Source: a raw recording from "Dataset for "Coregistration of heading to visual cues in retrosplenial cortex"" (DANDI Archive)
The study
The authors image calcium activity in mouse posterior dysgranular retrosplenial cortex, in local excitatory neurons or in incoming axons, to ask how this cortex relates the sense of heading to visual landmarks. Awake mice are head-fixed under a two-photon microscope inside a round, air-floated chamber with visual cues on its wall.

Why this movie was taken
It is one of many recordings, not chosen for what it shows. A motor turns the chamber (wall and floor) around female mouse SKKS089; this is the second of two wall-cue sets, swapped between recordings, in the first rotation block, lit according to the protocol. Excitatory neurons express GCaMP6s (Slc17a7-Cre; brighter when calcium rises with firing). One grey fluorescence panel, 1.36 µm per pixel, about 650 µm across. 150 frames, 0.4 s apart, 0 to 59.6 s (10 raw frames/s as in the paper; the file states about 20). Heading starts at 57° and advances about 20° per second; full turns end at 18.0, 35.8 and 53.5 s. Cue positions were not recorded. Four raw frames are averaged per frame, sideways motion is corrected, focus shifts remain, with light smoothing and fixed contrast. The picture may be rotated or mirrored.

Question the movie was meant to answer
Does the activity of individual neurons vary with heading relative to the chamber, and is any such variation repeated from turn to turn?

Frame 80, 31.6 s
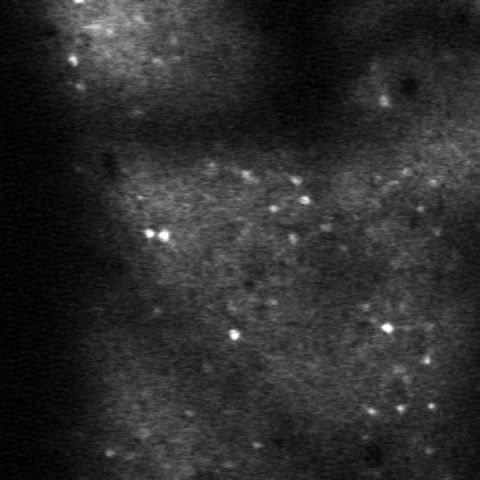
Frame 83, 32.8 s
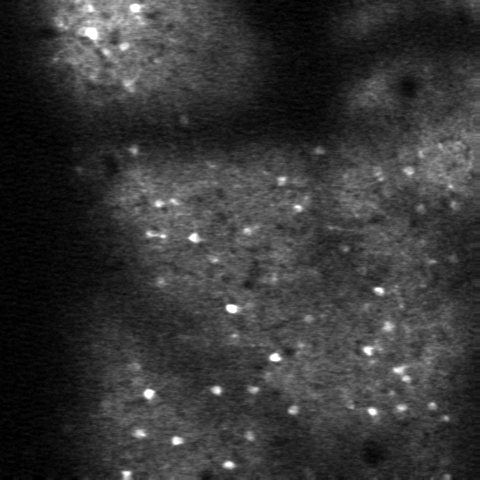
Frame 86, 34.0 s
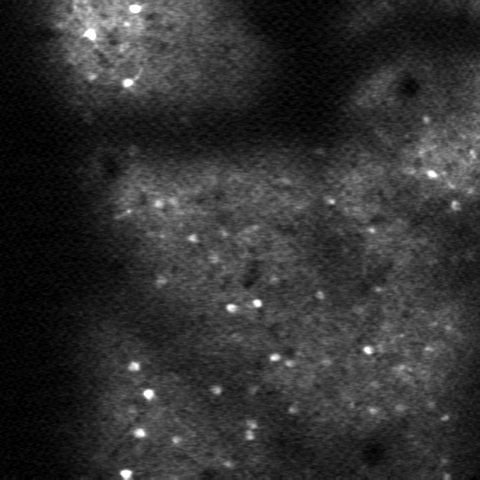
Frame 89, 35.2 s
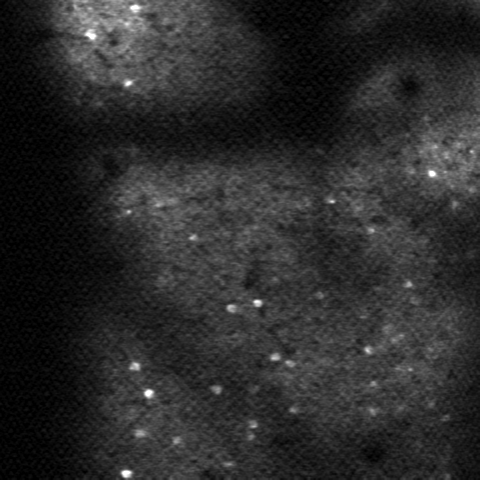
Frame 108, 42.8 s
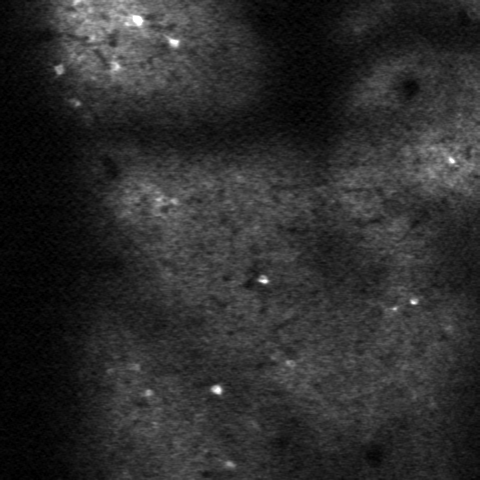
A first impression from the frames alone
A wide burst is followed by a lasting replacement of the active neurons. Seen: bright cell bodies rise from about nine at 32.0 s to about 27 at 32.8 s, scattered across the tissue islands between the shadows. Neurons bright through the first two turns then weaken, and newcomers remain. At 51.6 s the texture matches early returns closely, yet the lower left-of-centre neuron is only moderate, the right lower-left neuron is dark, and neurons first bright at 32–33 s dominate. Chamber rotation does not visibly mark this moment as special. Inference: a change of behavioural or arousal state, or an internal reset of the heading estimate, could shift which neurons are driven; a small depth offset may add some newcomers. The reset idea is a guess, since nothing in the movie reads out an internal heading.

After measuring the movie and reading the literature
Apparent neuron switch mostly follows a shifted focal plane
After the mouse's brain slips out of focus, many neurons flash together and a partly different set then looks active, but the background tissue has changed too and several of the lost neurons return as it recovers, so much of the apparent switch probably comes from imaging a slightly different slice of brain.

Two limits first. No z-stack, structural channel or behaviour video exists here, so neither depth nor mouse movement is measured directly. And background texture does not explain the whole effect.

The cortex repeatedly slips out of the imaged plane: background texture collapses at 6.0, 14.8, 24.0, 30.8-32.0 and 50.8 s, and partly near 58 s. Active cells rise in or just after 6 of 6 excursions; the burst at 32.8-33.2 s, from 31 to 60 active regions of 240, is the largest. Of its 44 strongest regions, 21 had been bright before, so a real burst is likely. Movement as its cause is inferred; locomotion is known to modulate retrosplenial neurons (PMC7438634).

Turnover is real as a picture. Of 12 steadily bright cells, 5 are lost at 37-47 s, whereas 0 of 14 were lost in a comparable earlier interval. But it is less lasting than described: only 2 of 12 are lost at 52-58 s, and of 18 newly seen burst regions only 2 are bright on average at 39-47 s and 2 at 52-60 s.

The first reader's key control, that texture at 51.6 s closely matches earlier returns, fails. Returns at 15.6 and 25.2 s match at 0.98; 51.6 s matches 15.6 s at 0.88, and 0.74 at lower left, where replaced cells lie. Dark silhouettes agree. From 34 to 47 s the tissue is less like the excursion plane than in any block before (0.27-0.32 against 0.35-0.49), then partly recovers. Sideways shifts are too small to explain this. None of the 5 lost or 7 gained cells at 37-47 s sits in tissue matching at 0.90 or better, and cells change more where tissue changes more.

Against this: texture and lag reduce the before/after deficit only from -0.43 to -0.19 (bootstrap -0.28 to -0.06). Kept cells overlap lost cells in local texture. At 52-58 s, well-matched patches still agree only at 0.66, against 0.80 earlier. Tissue far from cells changes less. A genuine state change may therefore add to the shift. A heading reset has no support, though its test was weak.

Two of 5 other movies show an abrupt ensemble change of this size, both with texture change. The nearest known work is z-motion confounding two-photon signals (PMC7318612). The source passages read describe only X-Y correction and remapping between recordings. I judge the turnover mainly a focal-plane artefact, about 70%.

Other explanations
1. Lasting behavioural or arousal state change on top of the shift (about 25% as the main cause). For: the residual above; newcomer at (x230, y308), local texture 0.95, bright at 32.8 and 51.6 s but not before. Against: about half of the deficit goes with texture; 3 of 5 lost cells regain signal with focus. No pupil or video.
2. Internal heading reset (about 3%). For: nothing direct. Against: before-to-after correlation is flat across heading offset (-0.08 to +0.06, no shifted peak). Weak test: the same measure before 32 s peaks at both 0 and 180 degrees with the half-turn-spaced excursions, so it was not shown to find a known heading code here.
3. Gradual drift or heading tuning (about 2%). Against: a step, 0 of 14 control cells lost earlier, heading-matched turns 1-2 agree at 0.74. For: similarity before 32 s also falls with lag (0.84 to 0.51).
4. Processing. Four-frame averaging, fixed contrast and the central crop do not themselves change which cells are lit at 32 s. Single-plane imaging with rigid sideways correction does leave depth and tilt uncorrected, and that can produce apparent turnover: this is the best explanation, not a separate rival. Noise frames (2.8, 8.0, 27.2, 35.6, 47.6 s) do not coincide with the step.
The burst: sweeping through depths may add cells (18 of 44 burst ROIs were bright in earlier excursion frames; 18 were never bright before), but 21 of 44 had been bright before and mean fluorescence rises 41.8 to 56.4, so a real burst is likely (about 75%).

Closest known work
Nearest: PMC7318612 (opened, passages). Axial shifts of several microns in behaving mice give apparent activity changes in single-plane two-photon imaging. Same: z-motion confound. Differs: synaptic boutons in V1; it says larger structures are less affected. Left as new: only this instance, a lasting tilted offset affecting which cell bodies appear in retrosplenial cortex, which is a case of a known artefact.
PMC5327464 (opened, passages): brain motion linked to locomotion onset and axial stability, hippocampus; no ensemble turnover.
PMC7438634 (opened, abstract and one Methods passage): locomotion modulates retrosplenial neurons more than V1; fits the burst, not the turnover.
PMC10060160 (opened, passages): thalamic head-direction gain and reset after cue shifts; closest to the reset idea, but with decoded heading and controlled cue shifts.
PMC10932540 (search abstract only): background.

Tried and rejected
Heading-offset search: flat but uninformative. Sideways misregistration: rejected; its first run stopped on a software error. Exact depth matching across 32 s: not achieved; no later window reached the pre-32 s match level at lower left. Dark-silhouette mask defined from the earlier or later epoch alone: same result; some self-match values exceed 1 because that calculation pairs a half with itself, so only between-block values are used. Excursions at 6.0, 14.8 and 24.0 s fall near headings 177, 355 and 180 degrees, suggesting a half-turn-locked cause; not pursued. Searches for abrupt ensemble transitions and z-drift confounds gave no direct match.

